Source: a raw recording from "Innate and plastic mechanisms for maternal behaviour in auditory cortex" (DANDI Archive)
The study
The authors image calcium in excitatory or inhibitory neurons of the auditory cortex of female mice while playing pure tones, recorded pup distress calls and altered calls. They ask how much of the cortex's sensitivity to pup calls is innate, and how experience with pups and oxytocin shape it.

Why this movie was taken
It is one of many unedited recordings collected to compare responses before and after virgins are co-housed with a mother and litter. This is the baseline of mouse NV28 (C57BL/6), a pup-naive virgin female. Pitch-shifted versions of a pup call were played; the session name gives call p26, listed as prototypical, and 6st, 3st and 12st (probably semitones). Sound times are not stored. One grey panel shows a calcium indicator (type not recorded) in inhibitory neurons in vivo; a cell brightens as calcium rises with firing. The clip is raw frames 75-308 of 980, 0 to 58.62 s, 0.256 s per frame. Each frame is a running mean of 5 (1.3 s), lightly smoothed, so fast changes are blurred. Contrast is fixed; flickering grain is photon noise. Motion and bleaching are not corrected. Scale and depth are not recorded; the picture may be rotated or mirrored.

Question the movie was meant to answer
Does calcium in these inhibitory neurons change while pitch-shifted calls are played, and if so, in which cells and when?

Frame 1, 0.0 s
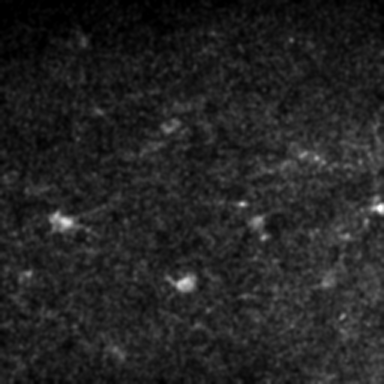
These are inhibitory interneurons in the auditory cortex of a living, pup-naive female mouse, scattered among excitatory neurons that carry no indicator and so stay dark. In mouse cortex generally, GABA-releasing cells are only about a fifth of neurons. Thalamic and local excitatory input drives them, and they in turn limit how strongly, how long and how selectively their neighbours respond to sound. When they fire, calcium enters through voltage-gated channels and the indicator brightens, then fades over a second or so as calcium is pumped out. The experiment asks whether shifting a pup call's pitch changes this inhibitory drive before the female has any maternal experience.

At the start, a few cells stand out: an irregular, multipolar soma with thin dendrites reaching into the neuropil, a rounder soma with one short stout process, and a very bright body cut by the field's edge. A fainter cell is a ring around a dark centre, as expected when indicator is excluded from the nucleus. Small bright spots are probably dendrites or axons crossing the focal plane. The bright cells may be firing, or may simply hold more indicator; one frame cannot separate these, so this is the baseline for later change.

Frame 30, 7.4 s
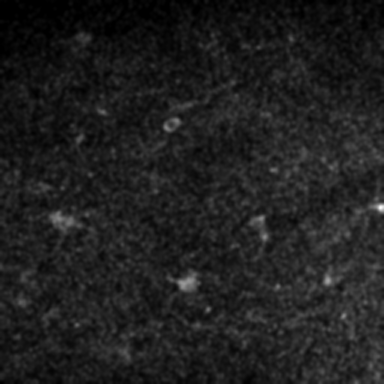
Several inhibitory neurons probably have brief calcium rises, one after another. The stubby-process soma and its process about double in signal over the surrounding neuropil by 3.1 s and fall back by about 5 s, which fits a short burst of spikes followed by calcium clearance. A neighbour nearer the field's edge peaks about a second later with a clearer ring of cytoplasm. As these fade, the lower mid-field and multipolar somata, which had dimmed, brighten together to about 5.4 s, each nearly doubling, and have fallen again by 7 s. The ring-shaped cell and the neuropil stay nearly flat, so this is no general gain in light.

The staggered peaks could mean that different inhibitory cells are driven at different times, or that some inhibit others. Tissue movement could also produce part of them: the edge soma flares near 2.3 s as a thick process appears, then the process retracts from view, and by 7.4 s a long neurite comes into view near the upper ring-shaped cell. Without sound times, none of this can be tied to a call.

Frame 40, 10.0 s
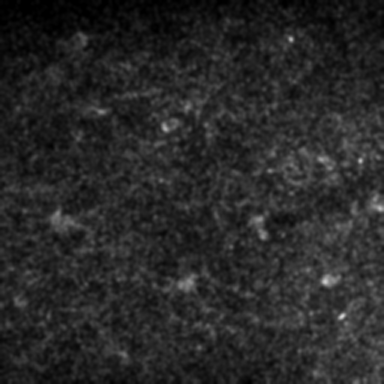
The tissue is probably shifting in depth, so this interval says more about which parts of the inhibitory neurons lie in the focal plane than about their firing. A long, thin neurite comes into view by 7.9 s, running from near the irregular soma past another cell body, and is lost by about 9.2 s. A calcium signal could light up a neurite, but here cell outlines change too: the closed ring of cytoplasm in the upper cell becomes a crescent, the stubby-process cell separates into two bright parts, and faint ring-like profiles and new puncta emerge elsewhere by 10.0 s.

The neighbour nearer the field's edge widens from a spot into a soma by 7.9 s and is brightest at 10.0 s. It may be gaining calcium, but its changing cross-section makes this uncertain, and makes its earlier brightening less convincing as activity. The cells that dim now cannot be called inhibited, and no clear shared calcium response emerges.

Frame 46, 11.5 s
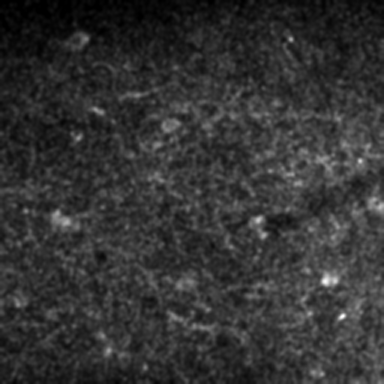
The focal plane is probably still moving through the tissue, now reaching a level that cuts along a blood vessel. A dark hollow beside the stubby-process neuron sharpens by 10.2 s and lengthens by 11.0 s into a band running toward the field's edge. Vessels look dark because plasma and blood cells carry no indicator, so this interneuron probably sits against the vessel wall.

Other cells fit the same shift: the upper crescent-shaped cell closes into a ring again, fine neurites come into focus in several places, and the lower mid-field soma fades steadily. The neighbour nearer the edge brightens further and becomes two-lobed from about 10.8 s. It could be gaining calcium, but the new shape points at least partly to a different slice through it.

The neuropil also brightens gradually across much of the field. Shared activity in interneuron dendrites and axons could do this, but so could a plane richer in labelled processes, so it is not yet evidence of a call response.

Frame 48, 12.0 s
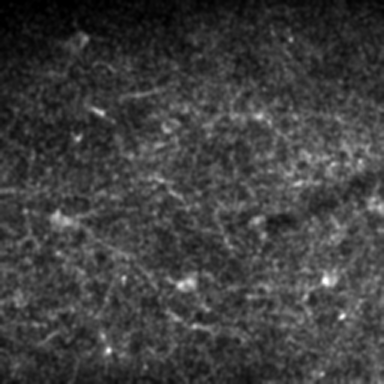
Inhibitory dendrites and axons brighten across the whole field, and the lower mid-field soma joins them. The neuropil gains about a quarter between 11.5 and 12.0 s, on both sides of the vessel, so the slow rise noted before has become fast. Shared excitation, perhaps from a call or from arousal, could load many processes with calcium at once. The lower soma, which had been fading, about doubles over the same half second, mostly between 11.8 and 12.0 s, and a short process appears on its side. Averaging over 1.3 s blunts fast rises, so the underlying changes were probably larger and quicker than they look.

Movement in depth may add to this. The multipolar cell shows a long, thin process, probably a dendrite, slanting toward the brightening soma, and unrelated neurites sharpen elsewhere, while the stubby-process cell and the upper ring-shaped cell lose contrast. The vessel stays in place, so any shift is mainly in depth. The lower soma remains a candidate calcium event; if activity caused it, the signal should decay over the next seconds while its outline holds.

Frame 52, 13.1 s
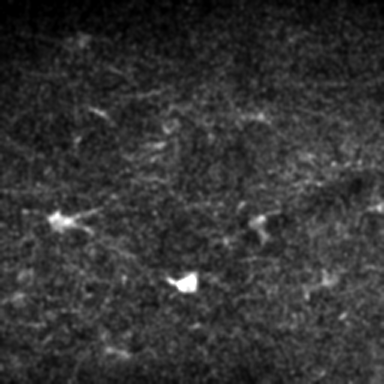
The neuropil's calcium signal peaks and begins to clear while the inhibitory somata keep brightening. It is strongest near 12.3 s, about twice its 9.5 s level across nearly the whole field, and loses a fifth by 13.1 s, as a short shared burst in dendrites and axons would. In other recordings from this mouse and two others, neuropil tends to brighten every 10.2 s counted from the start of recording, in one of them with labelled structures hardly changed. That beat predicts a peak here at 12.3 s. A sound schedule is the likely cause, so a call response is plausible, although no sound times confirm it.

The lower mid-field soma climbs steadily until it and its process reach the display limit, within an outline that is nearly constant from 12.3 s. The multipolar soma nearly doubles, with two dendrites, and the stubby-process cell recovers.

The plane is probably changing too: the slanting dendrite fades, the vessel hollow loses contrast and the neighbour nearer the edge weakens. Better centring could therefore explain part of the somatic gain. The lower cell's later decay, within a steady outline, remains the useful test.

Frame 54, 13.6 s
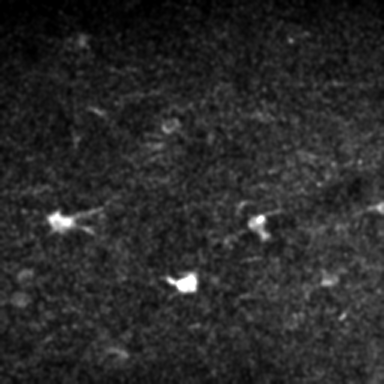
The interneuron somata still gain calcium while the neuropil returns toward its earlier level. The neuropil loses about another fifth from 13.1 to 13.6 s, and the small neurites below the upper ring-shaped cell fade with it, as calcium clearance from thin processes would produce. Calcium usually clears more slowly from a soma, which has less membrane for its volume, so somata outlasting neuropil fits one volley of shared drive.

The stubby-process neuron brightens most, by about two thirds, in both soma and process. The multipolar soma gains about a fifth, even with part of it at the display limit. The lower mid-field soma keeps its outline and shows no decay, but it is at the display limit, so rising and falling calcium there would look alike.

The focal plane probably shifts too. Near the field's edge two faint cell bodies become smooth, rounded profiles, a process reappears on the edge cell, and the stubby process regains a sharp, swollen end. Clearance would not bring new outlines into focus, so better centring may explain part of the somatic gain.

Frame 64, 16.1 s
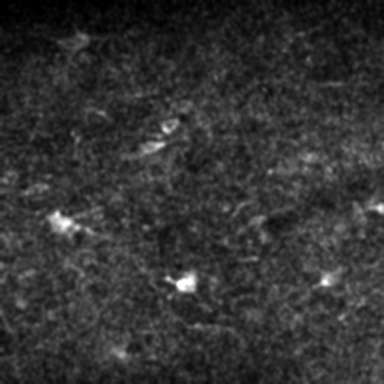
The interneurons that brightened together now fade together, as calcium clearance after a shared burst would produce, and then begin to recover. The lower mid-field and multipolar somata hold high to about 14.3 s and reach a minimum near 15.6 s, each having lost about a third or more, while keeping their positions and most of their outlines. This partly passes the decay test, although the lower cell's side process also fades and sharpens again.

The stubby-process neuron peaks near 14.1 s and then falls much further, to a patchy remnant barely above the neuropil. Calcium clearance should leave a recognisable resting soma, so this cell has probably left the focal plane.

From 15.6 s a second, field-wide rise begins. The neuropil gains nearly 30% by 16.1 s, the lower and multipolar somata brighten again, an elongated cell body emerges beside the upper ring-shaped cell, and the neighbour nearer the edge gains a compact bright soma. So many structures rising at once fits shared excitation, but the new bodies and sharper neurites also point to a depth shift, so the recovery is not yet clear evidence of renewed firing.

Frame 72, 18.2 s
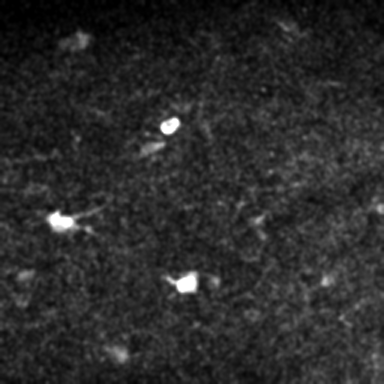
Most visible interneurons brighten with the neuropil, giving the best evidence of shared activity so far. The neuropil peaks near 16.9 s, about 1.6 times its 15 s level. The near-edge neighbour, the elongated cell, the stubby-process cell and fainter somata peak between about 16.6 and 17.7 s, and the multipolar and lower mid-field somata return to the display limit.

The upper ring-shaped cell is the strongest case. Its signal over the surround about triples from 16.1 to 18.2 s, with cytoplasm at the display limit around a small dimmer nucleus, while its position and outer size barely change. It is still rising about a second after the elongated cell beside it starts to fade, so neither a gain in light nor one change of plane easily explains both. Repeated spiking could keep its calcium climbing.

This rise comes about 4.6 s after the 12.3 s peak, between the expected 10.2 s beats, so arousal or spontaneous cortical activity is as plausible a cause as a call. After 17.4 s the neuropil, edge soma and fine neurites dim and the vessel hollow loses contrast, so some depth movement probably continues.

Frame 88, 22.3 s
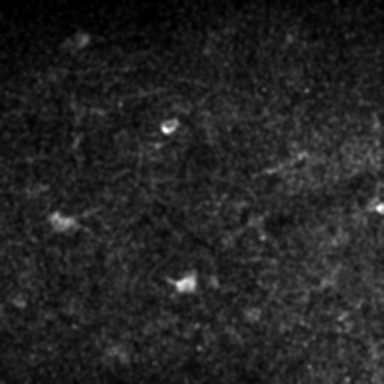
The three interneurons that brightened together now lose calcium together, which strengthens the case for a shared burst of firing. The ring-shaped, multipolar and lower mid-field somata stay at or near the display limit until about 19.5 s and fall steeply to about 20.7 s. Calcium pumping and indicator unbinding after spiking stops would give this second-scale decay. All three hold their positions and most of their outlines. The ring cell's nucleus looks darker as its cytoplasm dims, so its earlier filling probably reflected high calcium at least in part.

They then part ways. The ring cell brightens again by about a fifth near 21.5 s, within the same outline, so it probably fires briefly once more. The lower soma holds nearly level, while the multipolar soma keeps falling to 22.3 s.

Depth movement still contributes: the elongated neighbour is nearly lost by about 21.0 s, the edge soma brightens, and a long neurite appears above the vessel by 22.3 s. The edge cell's opposite change is therefore weak evidence of release from inhibition. Common excitation, perhaps from a call or from arousal, could explain the burst, but without sound times these cannot be separated.

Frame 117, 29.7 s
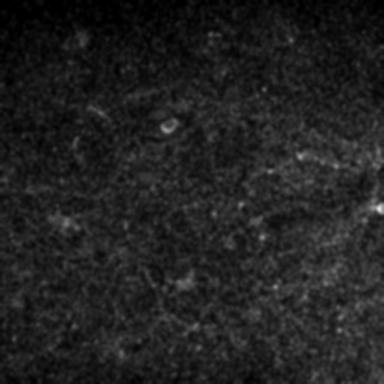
The three interneurons settle into a quieter state, with no new shared burst. The ring-shaped, multipolar and lower mid-field somata all drop further by about 23.6 s, then change much more slowly. The ring cell is the clearest case, because it keeps its place and a crisp ring of cytoplasm around a dark nucleus while dim. This is probably close to its resting calcium, with little firing.

The lower soma keeps fading to a patchy, low-contrast body by 29.7 s and loses its side process, while thin neurites come into view nearby, so it has probably also slipped partly out of the plane. Slow drift also fits the beaded neurite above the vessel, visible in part from 23 s and clearest at 28.4 s. Its beads run back to the edge cell's upward process, so it is probably that cell's dendrite; beaded dendrites are common in cortical interneurons. The edge soma stays among the brightest structures throughout, though it fluctuates, which argues against a general loss of signal. Any calls played here evoked no obvious somatic response.

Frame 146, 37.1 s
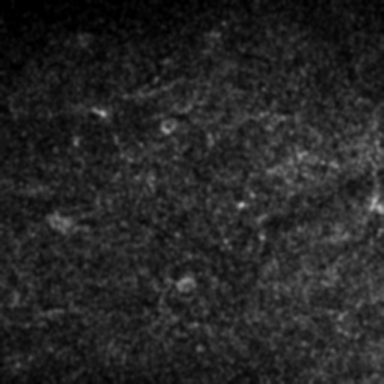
Two of the three interneurons from the earlier burst, the lower mid-field and multipolar cells, probably fire briefly again. The lower soma starts to brighten by 34.6 s, and both are brightest near 35.8 s, when its side process and the multipolar cell's dendrites also stand out. Both are dimmer by 37.1 s, a time course that fits calcium entry and clearance. The ring-shaped cell changes little, so any shared excitation was weaker or more selective than before.

Depth movement remains a rival explanation. The edge soma's upward process is visible at 32.3-33.3 s, absent at 34.6-35.8 s and back at 37.1 s, so the tissue probably moves back and forth, rather than only drifting slowly as I suggested. Near that cell, 34.6 and 35.8 s look alike, which favours real calcium gain between them. However, by 37.1 s the lower soma is a rounder profile with a dim centre, so part of its fall probably reflects a new slice.

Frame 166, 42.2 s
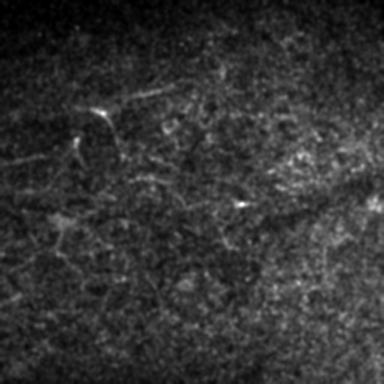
The processes of these inhibitory neurons brighten across the field after several quiet seconds, probably through both tissue movement and a rise in calcium. Nearly all of the change falls between 41.5 and 42.2 s, when the multipolar cell's descending dendrite, a curved process near the ring-shaped cell and many fine neurites appear, and the neuropil on both sides of the vessel brightens.

Movement is clearly involved. The curved process and a bright spot near the vessel's end are visible at 37.9 s, lost or faint by 40.4 s and back at 42.2 s, while a second spot nearby does the reverse. The plane therefore probably returns toward its 37.9 s level. The neuropil is much brighter than it was then, so widespread excitation, perhaps from sound or arousal, may be adding calcium in dendrites and axons, unless the plane has overshot into denser processes.

The somata do not join in: the ring cell, sharpest near 40.4 s, dims, and the lower soma blurs. A neuropil signal that fades while these neurites stay in focus would favour activity.

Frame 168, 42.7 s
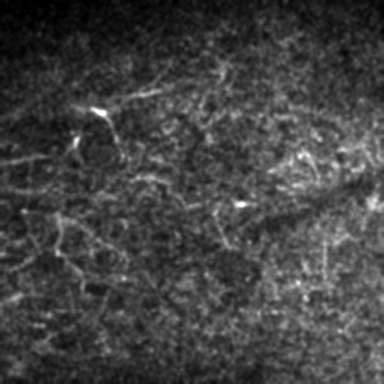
Calcium probably rises across the inhibitory neuropil at the same time as the focal plane leaves the cell bodies and enters a layer of their dendrites. The multipolar cell shows the movement best: its broad soma thins away from 42.2 to 42.7 s, while its descending dendrite sharpens and a second branch arcs away from the same point. A calcium rise would brighten the dendrites but would not remove the soma. The lower mid-field soma also fades into the neuropil and the ring cell weakens. The vessel stays in place, so the shift is mainly in depth, and it has probably gone past the 37.9 s level.

Yet the neuropil gains nearly another third in this half second, on both sides of the vessel. When structures exchanged between 37.9 and 40.4 s it changed by only about a tenth, so a new slice alone does not easily explain this. The rise also approaches the 43.0 s beat, three 10.2 s cycles after the 12.3 s peak, so a call response is plausible. A sound could cause both changes, since tones can trigger small whole-body twitches in mice [PMC13326863].

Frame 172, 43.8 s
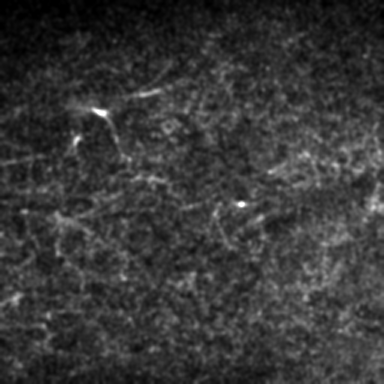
The field-wide brightening of inhibitory processes peaks and starts to clear, in step with the beat expected from other recordings. The neuropil is strongest near 43.1 s, about 2.2 times its 40.5 s level and brighter in every part of the field, then loses about a fifth by 43.8 s. The beat predicts 43.0 s, and the neurites that stand out resemble those of the 12.3 s peak more than those of other times. A short, probably sound-evoked calcium rise in interneuron dendrites and axons now looks likely, although no sound times confirm it.

Depth movement remains part of the scene. The curved process near the ring-shaped cell fades about as fast as the neuropil, but the multipolar cell's descending dendrite fades much faster, while a process extends from that cell toward mid-field and part of the stubby-process cell reappears at the vessel's end. Falling calcium alone would not reveal new structures, so the activity test I set is not cleanly passed. The brightest neurite segments hold their signal, which argues against a general loss of light. No soma shows a convincing new response.

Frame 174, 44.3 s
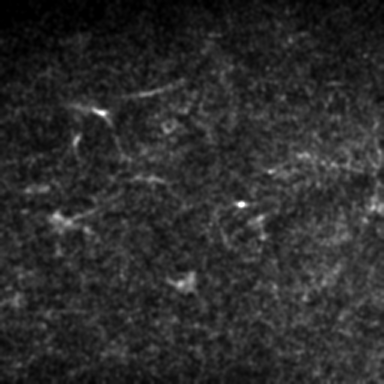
The neuropil's calcium signal keeps clearing while the focal plane probably returns to the layer of inhibitory cell bodies. The neuropil loses about another quarter in this half second, bringing it down by about 40% in 1.3 s from its peak, a pace that fits indicator decay after a brief burst. Movement is still needed to explain the exchange of structures. The multipolar soma, thinned away at 42.7 s, regains a compact, bright body in two steady steps, while its descending dendrite breaks up and fades. The lower mid-field soma re-emerges from the neuropil with a short process on one side, a small body near the vessel becomes fuller, and a separate short segment appears above the multipolar cell by 44.3 s.

Renewed firing could add to the somatic gain, because calcium in somata also rose as the neuropil cleared after 12.3 s, but it would not swap one set of structures for another. The short segment at the vessel's end stays bright, so the neuropil's dimming is not a general loss of light. If the somata brighten further within fixed outlines, activity becomes more likely.

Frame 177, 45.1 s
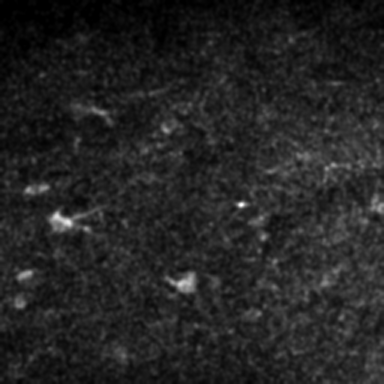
The focal plane is probably still settling into the layer of inhibitory cell bodies, so the somatic brightening here only partly passes the activity test I set. The multipolar soma brightens steadily from 44.3 to 45.1 s while holding its position and nearly its outline, and the lower mid-field soma fills in over the same steps. Shared firing could load both with calcium, as in the earlier burst.

But two small compact bodies also emerge near the field's edge below the multipolar cell, mostly between 44.5 and 44.8 s, and the short segment above it becomes fuller and two-lobed. These are probably somata or thick processes entering the plane. Meanwhile the arcing neurite in mid-field and the straight one above nearly vanish, the neuropil dims further, and a fine, sharply bent process appears toward the opposite side. Calcium clearance could dim processes, but would not produce this exchange. A later fall in both somata while the new bodies persist would favour firing.

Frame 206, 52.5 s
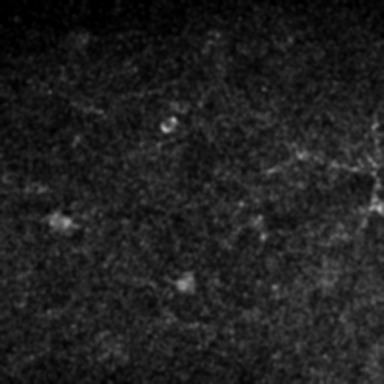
The multipolar, lower mid-field and ring-shaped interneurons probably fire together again, peaking near 46.3 s, although depth movement still shapes much of what is visible. All three brighten from 45.1 to 46.3 s, while the two small bodies near the edge gain little or nothing, so shared excitation fits better than a general gain in light. They then dim by 47.6 s, as calcium clearance would predict.

That fall does not pass my test, however. The small bodies fade too and are gone by 48.6 s, when the multipolar soma is blurred and has lost its dendrites, so the plane has probably moved.

The three cells recover by 49.9 s without those bodies. Then the multipolar cell dims first, while the ring stays crisp at 51.2 s, which could mean separate firing or a tilted shift. By 52.5 s the edge cell shows branching processes as the multipolar and lower somata fade, again suggesting a new slice. No call can be assigned to either rise.

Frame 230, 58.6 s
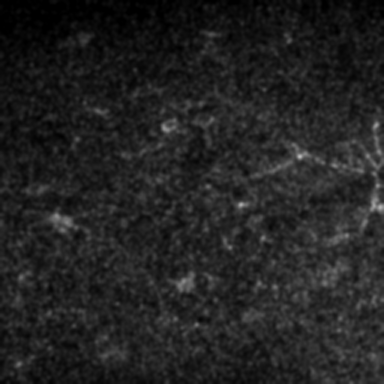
The multipolar and lower mid-field interneurons probably fire together once more, and the ring-shaped cell joins weakly. Both somata dim until about 54.5 s, then about triple and more than double over their surround, peaking near 56.7 s, when calcium signal also fills two of the multipolar cell's dendrites. The ring cell rises by about half, earlier, near 55.6 s. The multipolar soma is already fading at 57.6 s, the lower one mostly after that, a time course that suits calcium clearance after spiking.

Movement in depth is still a strong rival. The edge cell's branches vanish early, are weakest near the somatic peak and return sharply by 58.6 s, while small bodies beside both active cells appear near 56.6 s and fade. At 52.5 and 58.6 s, when the branches mark a similar plane, the two somata are nearly alike, slightly dimmer at the end, so no lasting rise in calcium is evident.

This peak comes about 10.3 s after the one at 46.3 s, which followed the 35.6 s peak by a similar interval. That matches the beat in other recordings, so a late effect of a sound, including movement, is possible but unproven.

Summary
Inhibitory interneurons of the auditory cortex restrain their neighbours' responses to sound. Their firing admits calcium, which brightens the indicator until calcium is pumped out. Here a few interneurons changed brightness repeatedly (the animal's state is not recorded). The lower mid-field and multipolar cells rose together near 5.4 s. At 12.3 s the neuropil about doubled across the field, and the lower, multipolar and stubby-process somata followed by 14 s. A second field-wide rise near 16.9 s included the ring-shaped cell, which brightened and faded within a fixed outline, the best evidence for firing. A quieter period followed. The lower and multipolar cells probably rose again near 35.6, 46.3, 50 and 56.7 s, with the ring cell joining clearly near 46.3 and 50-52 s and weakly near 55.6 s.

The neuropil doubled again at 43.1 s. Tissue also moved in depth throughout, and at 42-44 s the multipolar soma left the plane while its dendrites came into view. By 58.6 s somata were dim while the edge cell's branches were sharp, so no lasting calcium change is evident.

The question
This movie answers the question partly. Calcium probably changes in at least three inhibitory neurons: the multipolar, lower mid-field and ring-shaped cells. The clearest episode is 16-23.6 s; at 22.3 s all three are recognisable and well below their peaks. The rises near 5.4, 13-14, 35.6, 46.3, 50 and 56.7 s are weaker, because processes and small bodies came and went around them.

The best sign of a sound response is in the neuropil. In four of five other recordings checked, from this mouse and two others, neuropil tends to brighten every 10.2 s counted from the start of recording. The 12.3 and 43.1 s peaks here fall on that beat, probably a sound schedule. The other four beats in this clip gave little or nothing, and the 16.9 s rise is off the beat. Because sound times are missing, no rise is proven to be evoked by a call, and the movie cannot show whether pitch mattered. Changes in the edge cell cannot be separated from movement.

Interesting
First, the two on-beat neuropil peaks may be call-evoked calcium in interneuron dendrites and axons of a pup-naive female, present on some trials only. Depth shifts that exchange structures at other times change the neuropil little, which favours activity. Confidence is moderate. Sound times and call identities would test it directly, including whether some pitch shifts respond better.

Second, the lower and multipolar cells repeatedly brighten together, and their rises near 5.4, 35.6, 46.3 and 56.7 s share a phase about 3.5 s after the beat, though two cycles lack one. They may share excitatory input, arousal drive or electrical coupling, or move together. Confidence is low to moderate. Motion-corrected volumetric imaging with a calcium-independent second fluorophore and cell-type labels would test this.

Third, sound, movement and calcium may be linked. Tones can trigger whole-body twitches in mice [PMC13326863], and VIP interneurons in auditory cortex are activated during movement [PMC6751373], so a sound could shift the plane and raise calcium at once; equally, the shifts could create false activity. Confidence is low. Face and body video with the second fluorophore would separate these.

